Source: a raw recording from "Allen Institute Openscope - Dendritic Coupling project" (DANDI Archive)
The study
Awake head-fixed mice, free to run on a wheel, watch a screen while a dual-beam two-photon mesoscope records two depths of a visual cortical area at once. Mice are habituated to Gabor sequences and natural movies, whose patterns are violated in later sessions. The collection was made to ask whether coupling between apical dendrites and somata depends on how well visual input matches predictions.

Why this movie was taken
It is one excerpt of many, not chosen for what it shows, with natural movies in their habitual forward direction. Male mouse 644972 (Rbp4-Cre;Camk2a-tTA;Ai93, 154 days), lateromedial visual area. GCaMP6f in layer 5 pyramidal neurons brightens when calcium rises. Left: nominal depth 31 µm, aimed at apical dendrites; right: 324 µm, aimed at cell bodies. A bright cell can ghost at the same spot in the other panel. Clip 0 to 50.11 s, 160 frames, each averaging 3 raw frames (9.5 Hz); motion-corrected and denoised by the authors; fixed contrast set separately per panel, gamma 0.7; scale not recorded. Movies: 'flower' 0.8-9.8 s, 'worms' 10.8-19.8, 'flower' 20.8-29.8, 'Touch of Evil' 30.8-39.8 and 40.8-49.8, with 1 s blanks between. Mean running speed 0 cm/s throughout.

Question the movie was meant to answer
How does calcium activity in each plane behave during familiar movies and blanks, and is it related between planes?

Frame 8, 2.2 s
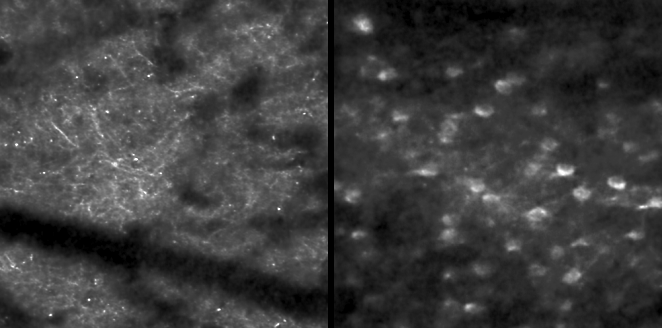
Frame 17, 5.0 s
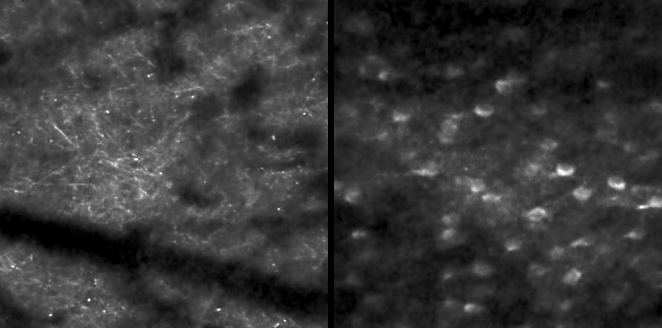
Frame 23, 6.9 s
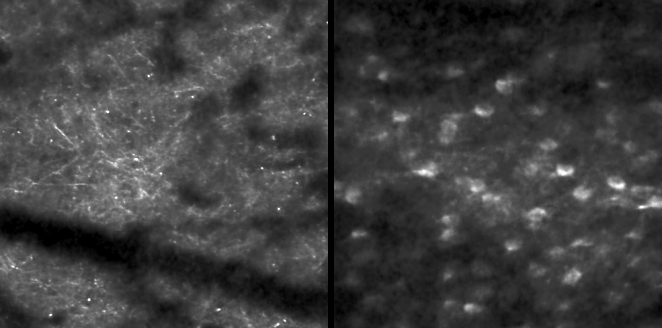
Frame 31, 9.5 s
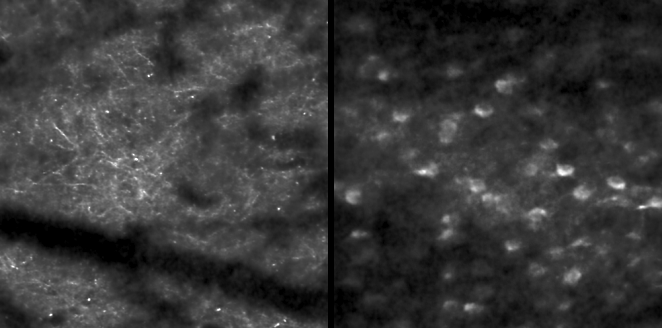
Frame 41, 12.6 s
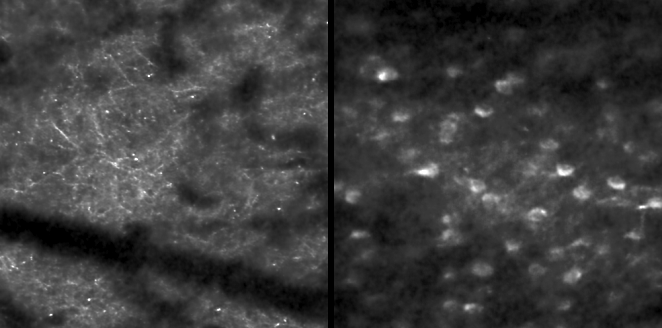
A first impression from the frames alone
One beaded process near the pia follows all five movie onsets while the layer 5 somata as a population do not. Seen: the same beads light together 0.9-1.6 s after each onset, across three movies, although once only faintly. No comparable onset response appears in the population of somata. Inference: even beads on a long thin path fit boutons of one labelled axon, so layer 1 may receive a transition signal that the local layer 5 somata do not share. The delay is long for a direct visual response, so arousal, an eye movement or movie content could be the trigger. Weak events at 14.2 and 39.4 s show that it is not exclusive to onsets.

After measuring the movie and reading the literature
Beaded axon's movie-start firing fails two days later
A string of synchronised beads near the surface of one mouse's visual cortex brightened just after five of five movie starts (one only faintly), but beads on the same path fired after none of five movie starts two days later, so a dependable 'a movie has begun' signal is not supported.

What cannot be tested comes first: no session-long onset average, no pupil or eye traces and no morphology are available, and each excerpt holds five onsets of one mouse. Cause and mechanism are therefore untested.

Within this excerpt the observation is real. About ten beads on an arc in layer 1 of LM covary (mean pair correlation 0.68, zero when shifted). Five of their seven peaks follow the five movie starts by 0.9-1.7 s. Allowing for choice among 378 superficial sites, p = 0.0003, and eight of the nine sites that follow at least four starts belong to this group. The fourth response is faint and carried mainly by two beads, and bead amplitudes differ from event to event, although denoising and averaging may contribute. Crosstalk and field brightness do not explain it. Regular beads without a visible shaft suggest boutons of one labelled axon; that is inference. Layer 5 axons in layer 1 are known in motor cortex. Its source is unknown, and no soma in view is a reliable parent.

The transition reading did not survive the other days. On P155 the same constellation is re-found at the registered shift (0.63). It is quiet in a 9.9 s blank, rises about 1.4 s after Gabors begin, which would suit a start signal, then shows thirteen peaks through the ongoing sequences. Its blank-to-Gabor contrast is ordinary for superficial puncta. On P156 seven puncta on the predicted arc (fixed-position p = 0.0002) fire 3-8 s into later movies and after 0 of 5 starts (p = 0.93); near each start they reach at most 2% of their own maximum. Limits: the plane differs, the first 20 s were quiet, and the shifted-window test alone would miss onset events below about half-maximum.

The claim that somata do not share the signal is fair as a count (0 of 71 sites follow four starts). One soma fired after both 'flower' starts, and the registered place peaked after the single one on P156, but both also fired at other times.

Best account: a visually modulated layer 1 axon whose firing favoured early movie time in one 50 s excerpt. Content, arousal and eye position remain open. The nearest paper opened, PMC9247711, already reports onset responses in minorities of layer 1 boutons in V1; movie episodes whose gain changes over weeks are also in print. What is left as new is one process, one day, in LM. No source paper for this dandiset was found.

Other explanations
1. Dependable layer 1 transition or movie-start signal: for, 5 of 5 onsets on P154 and the delayed rise after the P155 blank; against, 0 of 5 onsets on P156 and 13 peaks during ongoing Gabors. ~7%.
2. Early-movie content: for, 'flower' and 'Touch of Evil' starts were each repeated and answered on P154. A soma at (29,25) fired 1.1-1.4 s after 2 of 2 flower starts, and the registered place peaked 1.2-1.5 s after 1 of 1 flower start on P156, though both also had large values away from flower starts (0.3-0.6 and 19.2-19.5 s; 9.1-10.1 s). Against, for the axon: three different films answered on P154, the same three at 0 of 5 on P156. ~20% as sole cause.
3. Arousal or eye movement at onset: untested, no pupil data; running 0 cm/s. ~20%, overlaps with the leading account.
4. Chance: after selection p = 0.0003, but calcium events are few and one process supplies most of the sites. ~5%.
5. Crosstalk, brightness step, focus: against, checks. <2%.
6. Spines on a dim dendrite: no visible shaft over nearly half the field, but untestable without morphology. ~12%.
7. Axon of an imaged local soma: best P154 correlation 0.62, null 95% 0.63; a P155 candidate at (32,118), 0.87 against a null 95% of 0.83, fell to 0.47 on P154 and 0.62 on P156. Not established, not excluded.

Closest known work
Nearest: PMC9247711 (opened by keyword). Labelled frontal boutons in layer 1 of mouse V1, with minorities responding to stimulus onset (6.5% go, 8.5% no-go of 597). Same: onset responses in a minority of layer 1 boutons. Differs: known source, V1, task, gratings, many trials. What is left as new: one beaded process in LM in an Rbp4 line, with onset-locked firing on one day that is absent two days later.
PMC8397750 (opened by keyword): V1 neurons answer a Touch of Evil clip in sparse episodes, stable in time but unstable in gain over weeks. Differs: V1 cells, not layer 1 axons.
PMC12488484 (opened by keyword): ~65% of transients shared between boutons of one corticostriatal axon early in training. Differs: striatum, motor task.
PMC6086213 (opened by keyword): layer 5 axons in layer 1 of M1 as thin strings with varicosities. Differs: structure only.
PMC10860604 and PMC10192216 (opened by keyword): same mouse line, dendrite and soma ROIs.
PMC8397766 (not opened, abstract): movie responses drift across sessions more than grating responses.

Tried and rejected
Brightness or focus step. Crosstalk. Equal locking elsewhere in the superficial plane: 1 of 9 passing sites lies off the arc group. Selection alone (p = 0.0003). Parent soma: none robust over days. Link to the Y-shaped dendrite on P155: r = 0.50, but its transient is confined to about 14-18 s. P156 arc as a ghost of a soma: puncta SD is 1.7-4.4 times larger in the left plane and the result holds without the overlapping beads. A seed at (100,48) on P156 gave no arc. In mouse 621603, 5 of 65 soma-plane sites pass 4 of 5 onset windows, but 6 do at a 3 s shift. Effect of processing: each displayed frame averages 3 raw frames after the authors' denoising, which can blur timing and alter single-bead amplitudes, so bead-to-bead differences may be partly processing; averaging could not create a ten-bead arc that recurs at the registered place the next day. Excerpting 50 s can produce an unrepresentative 5 of 5, and the P156 clip suggests that it may have. There is no projection.

